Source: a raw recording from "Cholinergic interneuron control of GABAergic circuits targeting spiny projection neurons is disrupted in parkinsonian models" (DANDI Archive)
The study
The authors ask how striatal cholinergic interneurons, which release acetylcholine, control GABAergic circuits onto spiny projection neurons, and compare healthy mice with mouse models of Parkinson's disease.

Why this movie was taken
It is one of many repeated trials, collected to measure electrically evoked acetylcholine release in control and Parkinson's-model slices. This is a control male C57BL/6 mouse (mouse 2, slice 2, field 1, trial 1); any drug in the bath is not stated here. A live 280 µm sagittal brain slice is imaged in striatum by two-photon (920 nm) with GRAB-ACh3.0, a membrane sensor that brightens when it binds extracellular acetylcholine. Left: fluorescence, fixed contrast. Right: dF/F against the 3 s before the pulse, from -20% (black) to +150% (white). The disc is 50 µm across; black corners and central dot are unscanned. The clip runs 0 to 9.247 s, 181 frames, about 51 ms apart. One electrical pulse is logged at 4.95 s, from a bipolar electrode outside the field. Frames are smoothed over three frames and in space, more strongly on the right, so fine detail and exact onset are blurred. Flicker is photon noise; motion and bleaching are uncorrected. No cells are labelled. The trial was not chosen for its content and may be uneventful.

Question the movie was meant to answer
Does the acetylcholine signal change around a single electrical pulse in control striatum and, if so, when, where, how much and for how long?

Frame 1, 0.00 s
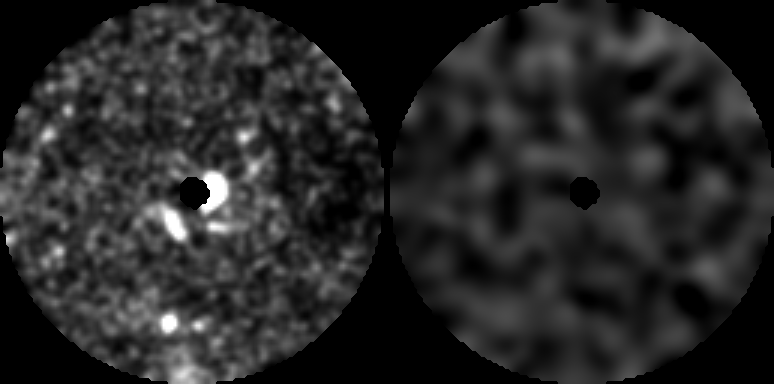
Striatal neuropil is at rest here, in a slice where acetylcholine comes mainly from cholinergic interneurons. These cells make up only a percent or two of striatal neurons, but their dense, varicose axons reach nearly everywhere. From other work, many fire spontaneously even in slices, and acetylcholinesterase clears what they release quickly. Muscarinic receptors on spiny projection neurons, and nicotinic receptors on GABAergic interneurons and dopamine axons, read out the rest.

GRAB-ACh3.0, built on a muscarinic receptor, sits in the membranes of cells expressing it and reports acetylcholine reaching them from outside, not the releasing axons themselves. The fine, grainy fluorescence across the disc fits sensor spread over tangled thin processes. The dimmer zone on one side may be a soma or fibre bundle with little sensor membrane, and the few intense spots and short rods near the centre could be sensor-rich processes, aggregates or autofluorescence; none can be identified.

The pulse at 4.95 s should fire local axons together, testing how much acetylcholine they release and how long it lasts. For now the neuropil averages about 5% above its reference level, among scattered weak patches that photon noise explains. One frame cannot say whether this small offset is extra tonic acetylcholine or simply sensor not yet bleached. Tonic acetylcholine would in any case be hidden in the baseline, so a quiet picture is not evidence of its absence.

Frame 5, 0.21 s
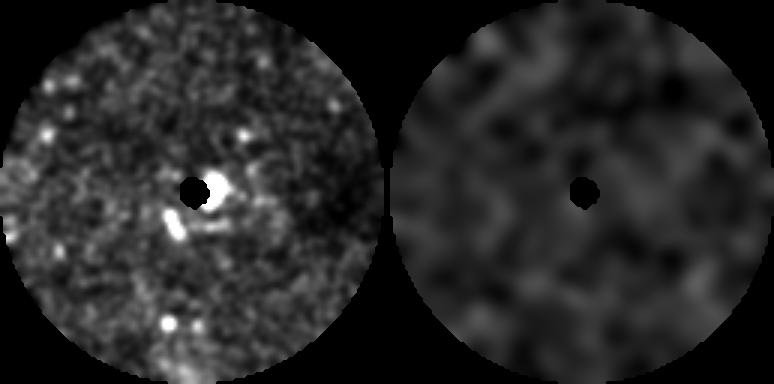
The striatal neuropil stays at rest over these 0.2 s, with no acetylcholine rise that stands out from noise. Its average dF/F remains about 5-7% above the reference level, without a clear step. Weak patches form and dissolve in new places within one or two frames, and none grows or spreads as transmitter diffusing from a release site might. Photon noise explains them, although a very small release from a few varicosities could hide beneath it.

The intense spots and rods near the centre, and the dim zone to one side, hold their positions. They are therefore lasting features of the tissue or of sensor expression rather than brief release events, though this does not settle what they are.

A signal without transients is compatible with interneurons that are silent, or that fire out of step with one another: acetylcholinesterase and the sensor's own kinetics would blend scattered release into a steady level, which dF/F subtracts.

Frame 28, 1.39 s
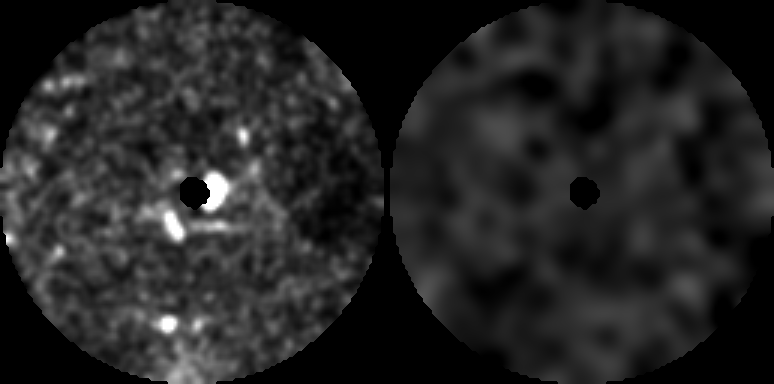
Striatal acetylcholine shows no transient above noise across this second or so, but the neuropil signal sinks slowly, from about 6% above the reference level to about 2%. From other work, cholinergic interneurons pace spontaneously at 2-10 Hz without synaptic input (PMC6587740), so any active axons here could have released several times by now. If many had fired together, the sensor should have brightened across much of the disc, but no such rise appears. This argues against a large synchronous spontaneous release, not against scattered firing.

The slow, shared fall is more likely sensor bleaching as scanning begins than acetylcholine draining away, because other control recordings in this study begin with a similar fall. A small drop in tonic acetylcholine cannot be separated from it.

The most variable dF/F patches lie in and around the dim zone, where sparse sensor gives few photons and dividing by a low baseline exaggerates noise. They change place and sign between the frames, so they do not mark a release hotspot. The bright rods and spots stay put, so the tissue has not drifted.

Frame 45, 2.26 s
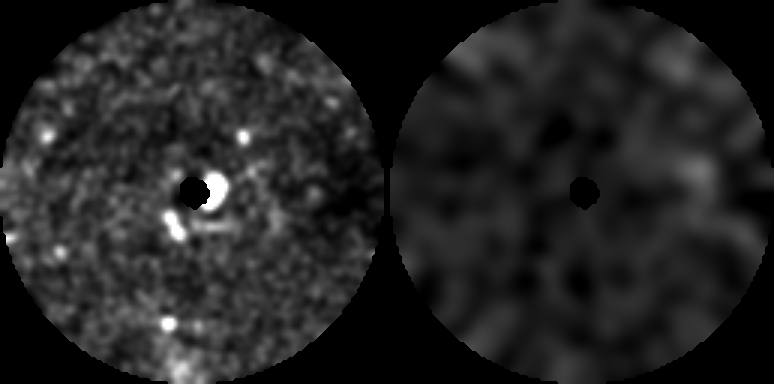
Striatal acetylcholine remains at its resting level, with no rise shared across the neuropil. Two compact dF/F patches in and beside the dim zone stand out slightly, one at 1.70 s and another now. The first is absent about 0.15 s before and after. In other work, GRAB-ACh3.0 binds acetylcholine within roughly a tenth of a second but lets go over hundreds of milliseconds to seconds, so a real local release should leave a fading trail. Its abrupt loss favours photon noise over a low baseline. The present patch is newly arisen elsewhere and can be judged only by whether it persists.

The dim zone's edge looks less distinct now, probably because few photons come from it; the bright rods and spots nearby have not moved, which argues against tissue drift.

The reference window began at about 1.95 s, so from here near-zero average dF/F is partly built in and says little about tonic acetylcholine.

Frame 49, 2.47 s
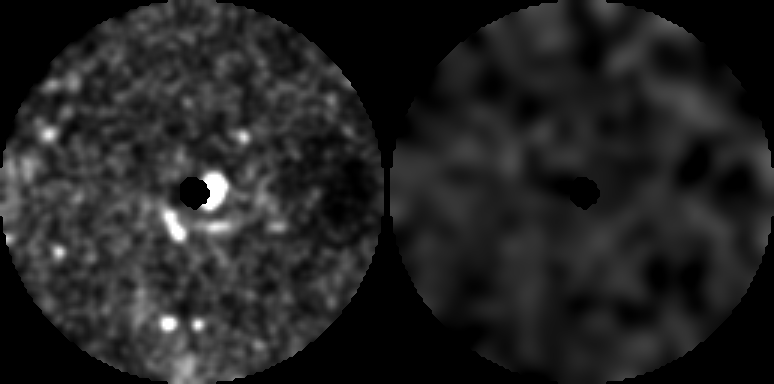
Striatal acetylcholine stays at rest, and the patch left open at 2.26 s can now be judged: it weakens within 0.1 s and its site falls below baseline by 2.41 s. Acetylcholinesterase can clear transmitter that fast, but in other work the sensor lets go more slowly, and the end of a release would not normally drive the signal below baseline. Photon noise in the sensor-poor dim zone is the better explanation. That zone's edge is distinct again, so its earlier blurring was also noise.

Two small bright spots do vary in opposite directions: one above the centre dims over about 0.2 s while the fainter of a pair near the lower edge brightens. Acetylcholine bathing the neuropil should not act so selectively, and the tissue around them does not follow. Photon noise or a slight focus shift is likelier; the spots are lasting in position, but not strictly constant in brightness as I said earlier.

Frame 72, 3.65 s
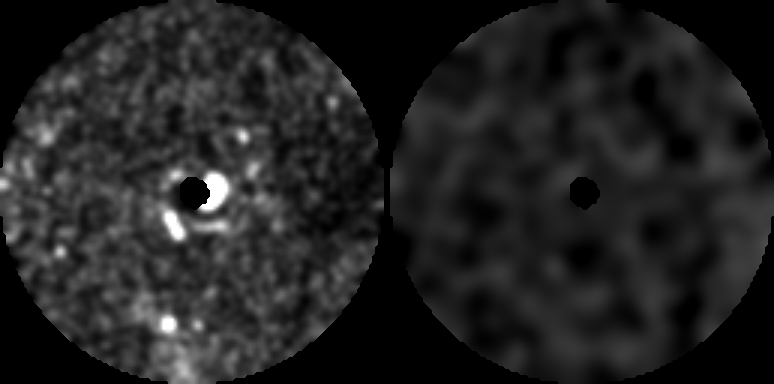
Striatal acetylcholine shows no shared rise or fall over these 1.2 s, so the slice is still at rest about 1.3 s before the pulse. This interval lies inside the reference window, which fixes the average near zero but would not hide a brief transient: a synchronous burst from cholinergic axons would still stand above the rest of the window. None does. Weak dF/F patches, including a band above the dim zone at 2.88 s, are gone by the next frame shown, about 0.2 s later. Sensor unbinding over hundreds of milliseconds or more should leave a trace, so photon noise explains them better than release.

The small spot above the centre brightens again by about 3.08 s and then weakens, without its neighbours following. Its earlier dimming was therefore reversible fluctuation, not progressive bleaching or loss of sensor. Scattered, unsynchronised interneuron firing remains possible, but this field cannot resolve it.

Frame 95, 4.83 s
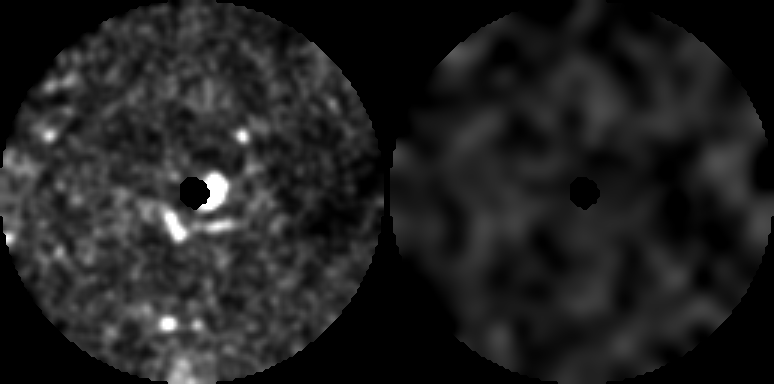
The striatal neuropil reaches the pulse, now about 0.12 s away, with acetylcholine still at its resting level. No rise is shared across the field, and the three-frame smoothing should not yet mix in any response.

This quiet matters for what the pulse will test. In other work, recent release depresses cholinergic terminals by using up releasable vesicles and engaging M2/M4 autoreceptors. With no synchronous burst visible in the preceding seconds, the axons have probably not been depressed together, although scattered firing could still keep the autoreceptors partly active.

Weak dF/F patches keep changing place in and around the dim zone: a curved one at 3.85 s and a compact one at 4.21 s are both lost by the next frame shown, about 0.2 s later. The patch there now is no stronger, so it is no early sign of release. The rods and spots hold their positions, so a later field-wide brightening would be hard to blame on drift.

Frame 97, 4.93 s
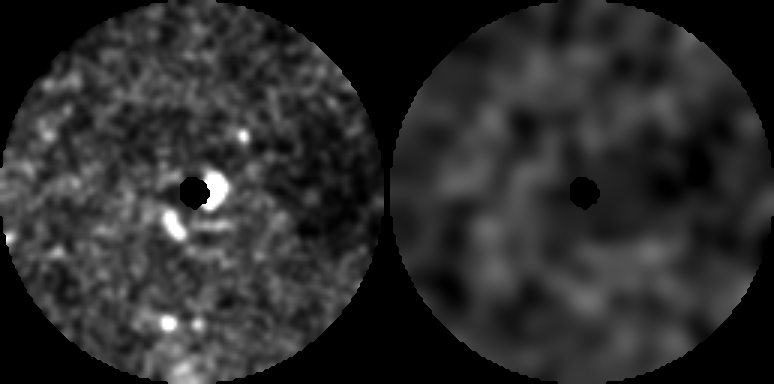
The striatal neuropil begins to show acetylcholine from the pulse: sensor signal averages about 15% above baseline across the disc, against about -1% at 4.83 s and 3% at 4.88 s. This frame is stamped about 20 ms before the pulse, but it takes roughly 51 ms to scan and is smoothed with the next frame, so it can carry early response and cannot give a true onset. The slight lift at 4.88 s can likewise come from smoothing. Cholinergic axons firing together would produce such distributed brightening, because their varicosities are dense throughout striatum. The rise already exceeds any shared fluctuation at rest, though one frame cannot show how long it lasts.

The outer neuropil has risen less than the tissue closer in. Its points are scanned at a different moment within the frame, so this need not mean that acetylcholine spreads outward. The dim zone, and the tissue between it and the central bright structures, have not yet risen. The former has little sensor membrane and therefore few photons; the latter may hold fluorescence that does not respond to acetylcholine.

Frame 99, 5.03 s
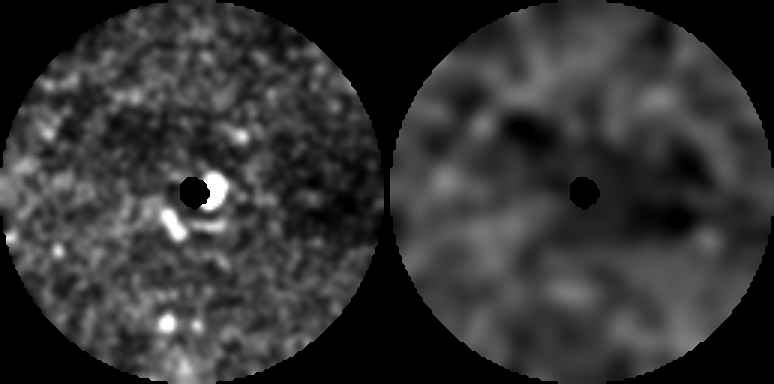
The striatal neuropil is now responding fully to the pulse: acetylcholine rises across most of the disc, confirming the lift at 4.93 s. The signal strengthens by 4.98 s and holds at 5.03 s, averaging about 25% above baseline, with roughly a third of the neuropil above 30%. Unlike the earlier patches, this rise is shared and lasts through successive frames.

The pulse probably fires many cholinergic axons directly, and calcium entry then triggers vesicle release from their varicosities. Release sites scattered through the tissue would explain why opposite sides brighten together, with no visible wavefront. The rise over about 0.1 s reflects sensor binding and frame smoothing as well as release.

The dim zone rises late: it has barely moved at 4.98 s and reaches roughly 15-20% by 5.03 s. Acetylcholine may be diffusing into a region with few release sites of its own, but the photon count there is low. The strip between the dim zone and the central bright structures stays at baseline, and a small area beside those structures dips below it. Little responsive membrane, acetylcholine-insensitive fluorescence and noise could explain these, so they do not show that acetylcholine is absent there.

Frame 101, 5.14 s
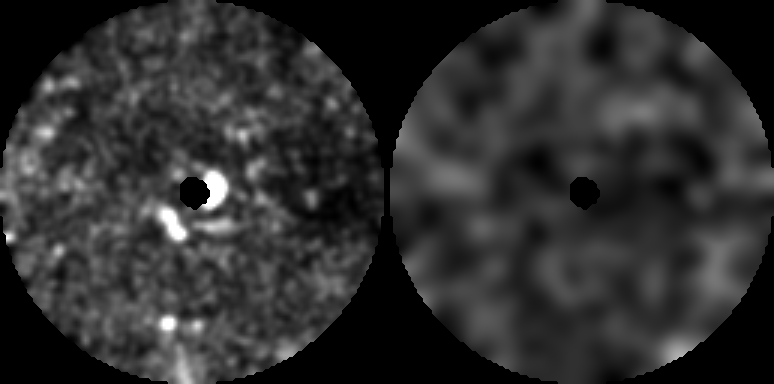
The striatal acetylcholine response is already weakening less than 0.2 s after the pulse. The neuropil signal, about 24% at 5.03 s, eases to about 20% by 5.09 s and 17% by 5.14 s. The peak therefore falls near 4.98-5.03 s, though smoothing blurs its timing. The dim zone runs slightly behind: it reaches its own peak, about 20%, at 5.09 s while the surrounding neuropil is falling. Late diffusion into a region with few release sites is possible, but its sparse sensor makes the timing uncertain.

A single pulse should release one brief volley of vesicles, after which acetylcholinesterase and diffusion clear the transmitter. The visible fall should lag behind that clearance, because the sensor must also unbind. The drop is shared across the neuropil and larger than resting fluctuations, so it is not noise. It starts faster than the unbinding reported for this sensor in other slices, 0.9-3.7 s (PMC9363114).

Stronger patches remain above the dim zone and near opposite edges, but they change shape, so they cannot be mapped to release sites. The area beside the central structures that dipped below baseline partly fills in by 5.09 s, so its dip was probably noise, not a lasting gap in acetylcholine.

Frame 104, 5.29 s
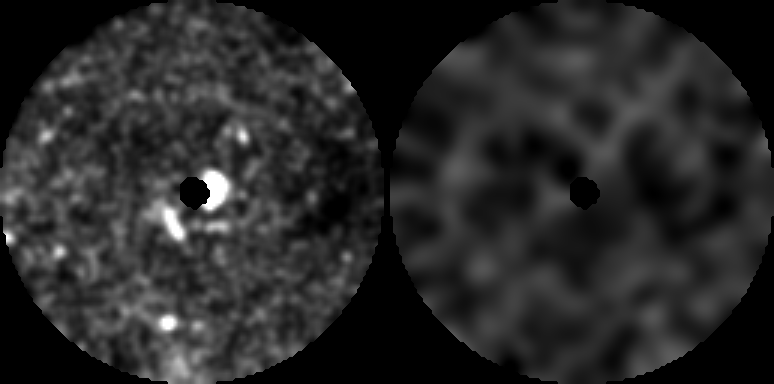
The striatal neuropil is losing its evoked acetylcholine signal. The decline continues through 5.19 and 5.24 s, leaving an average of about 9% above baseline a third of a second after the pulse. The fall is smooth, close to a single exponential with a time constant near 0.25 s.

The stronger patches above the dim zone and near the edges fade along with their surroundings, with no outward spread. That fits clearance throughout the tissue, with acetylcholinesterase breaking transmitter down close to scattered release sites and no visible second wave of release. In other striatal slices, slowing acetylcholinesterase prolongs the GRAB-ACh3.0 signal (PMC13449880), so enzyme activity can set part of this decay. The central rods and spots stay in place, so a large focus shift is unlikely to explain the loss.

The signal has more than halved within about 0.3 s of its peak. Even so, this real response takes several frames to fade; resting patches that vanished or turned negative within about 0.1 s fell faster than it does, which supports reading them as noise.

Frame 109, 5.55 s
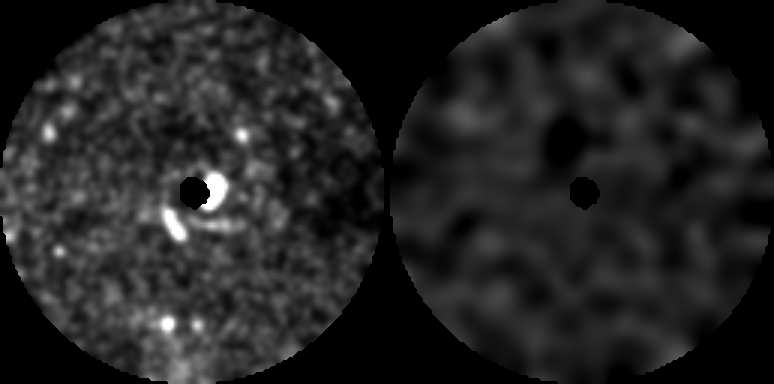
The striatal neuropil has lost most of its evoked acetylcholine signal by about 0.6 s after the pulse. The residue, about 9% at 5.29 s, thins from 8% to 4% through 5.34-5.45 s, and by 5.55 s averages about 2%, or some 3% above the level just before the pulse, among patches no larger than those at rest. The fall is now slow simply because little signal is left; it continues the earlier exponential decline. Free transmitter has probably long been cleared, with the last sensor molecules releasing it, though continued weak release cannot be excluded. No second field-wide rise appears, so this field shows no synchronous rebound burst.

A patch just above the centre dips below baseline from about 5.45 s. It is too local to suggest a shared pause in tonic release, and it is no deeper or broader than dips that appeared elsewhere before the pulse, so photon noise is the better explanation. The fainter of the lower pair of spots also brightens and the spot above the centre becomes more compact, both within their usual scatter.

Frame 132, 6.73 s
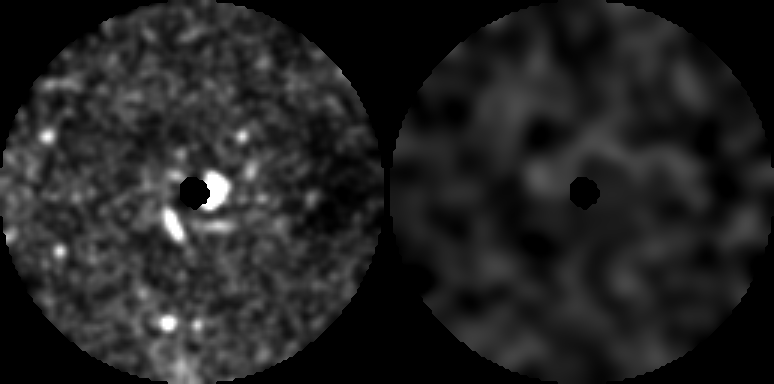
Striatal acetylcholine is back at its resting level and stays there, so the visible response to the single pulse lasted roughly 0.6-0.7 s before merging with noise. From 5.75 to 6.73 s, the neuropil averages close to zero in weak, shifting patches like those before the pulse, with no second rise shared across it. Cholinergic interneurons that recover and fire out of step would look the same.

In other work, these cells can pause after synchronous activation, through afterhyperpolarization and dopamine D2 receptors. A strong pause in tonic release might pull the whole field below its level just before the pulse, but no shared drop appears; a small one would be lost in noise and slow bleaching.

The dip above the centre at 5.55 s has broken up by 5.75 s, and the fainter lower spot dims and then recovers, as noise would. The weak curved band near the centre at 6.73 s is no stronger than resting patches.

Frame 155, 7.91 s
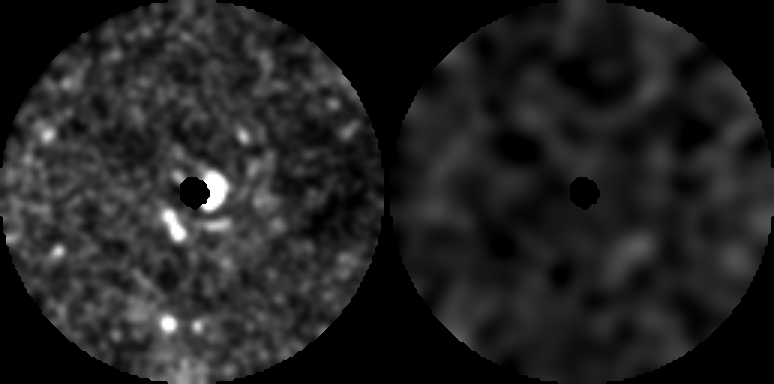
Striatal acetylcholine stays at its resting level up to about 3 s after the pulse, with no delayed or repeated release shared across the neuropil. The curved band at 6.73 s is gone by 6.94 s, and the compact patch now below the centre is absent at 7.71 s, so both look like noise; a small local release there cannot be strictly excluded.

The tissue's return to baseline reports only the transmitter. In other work, muscarinic signalling through G proteins can outlast acetylcholine by seconds, so spiny projection neurons and the cholinergic terminals themselves may still be modulated here, unseen by this sensor. Whether the terminals have recovered their releasable vesicles is also unknown, because only a second pulse would test it.

The neuropil now averages about 2% below the reference level. This continues the slow fall that has run since the recording began, so bleaching explains it better than a pause in tonic release, though a small pause could be mixed in. The fainter lower spot and the horizontal rod both dim at 7.71 s and are back now, without moving, a brief fluctuation rather than lasting loss of focus.

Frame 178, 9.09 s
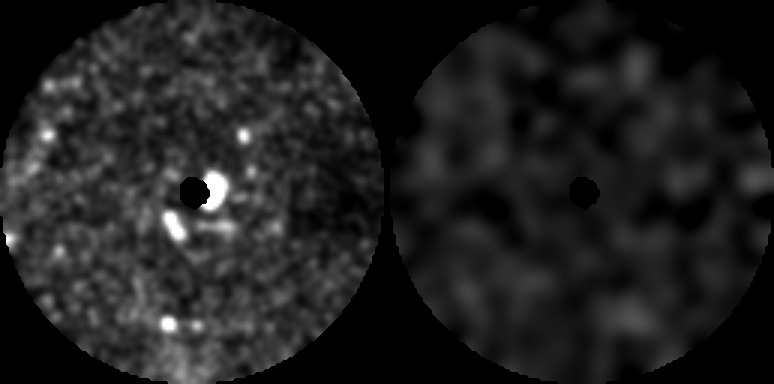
Striatal acetylcholine stays at its resting level to about 4.1 s after the pulse, with no late release shared across the neuropil. A broad patch in the dim zone at 8.12 s is gone by 8.32 s, and part of that area then falls below baseline; the compact patches there at 9.09 s are no stronger than those before the pulse, so noise explains them. The rods and spots hold their positions. Neuropil dF/F remains about 2% below the reference level; slow bleaching probably accounts for this, and it could mask a small rise in tonic acetylcholine.

Taken together, one pulse gave one distributed acetylcholine transient: about 25% on average, peaking within roughly 0.1 s, falling with a time constant near 0.25 s and lost in noise by 0.6-0.7 s. This fits a single synchronous volley from cholinergic axons, cleared throughout the tissue, probably by acetylcholinesterase. One trial cannot separate direct axon firing from recruitment through local circuits, or show how reliable the release is.

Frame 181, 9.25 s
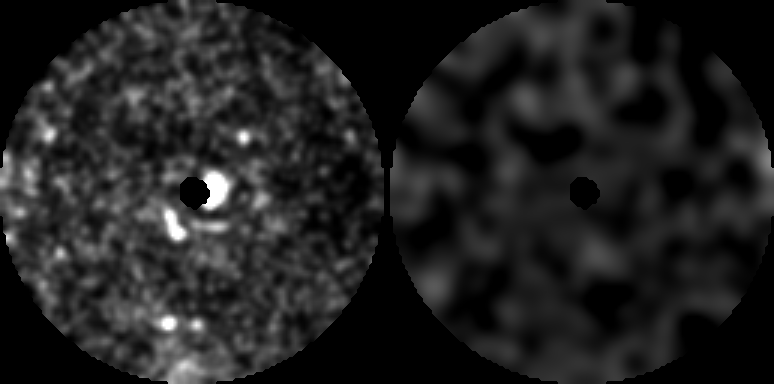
Striatal acetylcholine ends the recording at its resting level, about 4.3 s after the pulse, with no late release shared across the neuropil. The dF/F patches become stronger at 9.25 s, but they go both above and below baseline, side by side. Acetylcholine release, or a pause in tonic release, should instead push neighbouring neuropil the same way. As the last frame has no following frame to be averaged with, its photon noise is probably just less smoothed.

A dip above the centre deepens from 9.14 to 9.25 s. Neighbouring frames share raw data, so this brief persistence is weak evidence, and the movie ends before it can be tested; a local fall in acetylcholine is unlikely because the surrounding tissue does not follow. The rods and spots hold their positions, so nothing here changes the reading of a single, brief, evoked transient. Whether the terminals could release as much again remains untested.

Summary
Striatal cholinergic interneurons send dense, varicose axons through the neuropil, and GRAB-ACh3.0 on surrounding membranes reports the acetylcholine they release. From 0 to 4.83 s the tissue rests: weak dF/F patches come and go without a shared rise, so no large synchronous release is visible, though scattered tonic firing could be hidden in the baseline. Beneath this the neuropil signal sinks slowly, from about 6% above the reference level at the start to about 2% below it at the end, most likely because the sensor bleaches.

The pulse at 4.95 s then evokes acetylcholine across most of the disc at once. The signal averages 15% at 4.93 s, where scan timing and smoothing blur onset, and peaks at about 25% at 4.98-5.03 s. Opposite sides brighten together, as expected if many axons release one volley from distributed varicosities. The signal falls to about 9% by 5.29 s and 2% by 5.55 s, probably because acetylcholinesterase and diffusion clear the transmitter and the sensor then unbinds. From 5.75 to 9.25 s acetylcholine stays at rest, with no visible rebound or shared drop beyond the slow decline.

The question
Yes: acetylcholine rises after the single pulse. The rise is distributed over most neuropil. The dim zone also responds, by about 20%, but peaks slightly late, at 5.09 s; only the strip between it and the central bright structures shows no rise. The neuropil averages about 25% above baseline at 4.98-5.03 s, with a third of it above 30%. It more than halves by 5.29 s, decays with a time constant near 0.25 s and is lost in noise 0.6-0.7 s after the pulse. The frame at 4.83 s shows the rest state, 4.98-5.03 s the peak, 5.09-5.65 s the decay and 5.75 s onward the return.

The movie clearly answers whether, roughly when and how much on average, but only partly exactly where, because noise and smoothing limit local precision. One control trial says nothing about Parkinson's models or reliability.

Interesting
First, the evoked signal decays with a time constant near 0.25 s, faster than the 0.9-3.7 s off-kinetics reported for this sensor in other slices (PMC9363114). Three other control recordings in this study also fall to less than half of peak within about 0.3 s, so it is not a quirk of this trial. Acetylcholine may be cleared very rapidly here and the sensor may release it faster than reported. Confidence is high in the fast decay, low in its cause. Trials with and without an acetylcholinesterase inhibitor would test it.

Second, the neuropil shows no visible rebound or shared pause after the pulse. The interneurons may return to unsynchronised firing, or tonic release may be too low for a pause to show. Confidence is low, because a dip of one or two percent would be lost in noise and bleaching. Cell-attached recordings during imaging, plus a muscarinic antagonist to reveal the sensor's acetylcholine-free floor, would help.

Third, the dim zone peaks 0.05-0.1 s after the surrounding neuropil. A soma or fibre bundle without release sites might receive acetylcholine late, by diffusion from its edges. Confidence is low: its photon count is small, and the dimmest tissue in other control recordings shows no clear lag. Averaged, unsmoothed repeats of this field would test it.

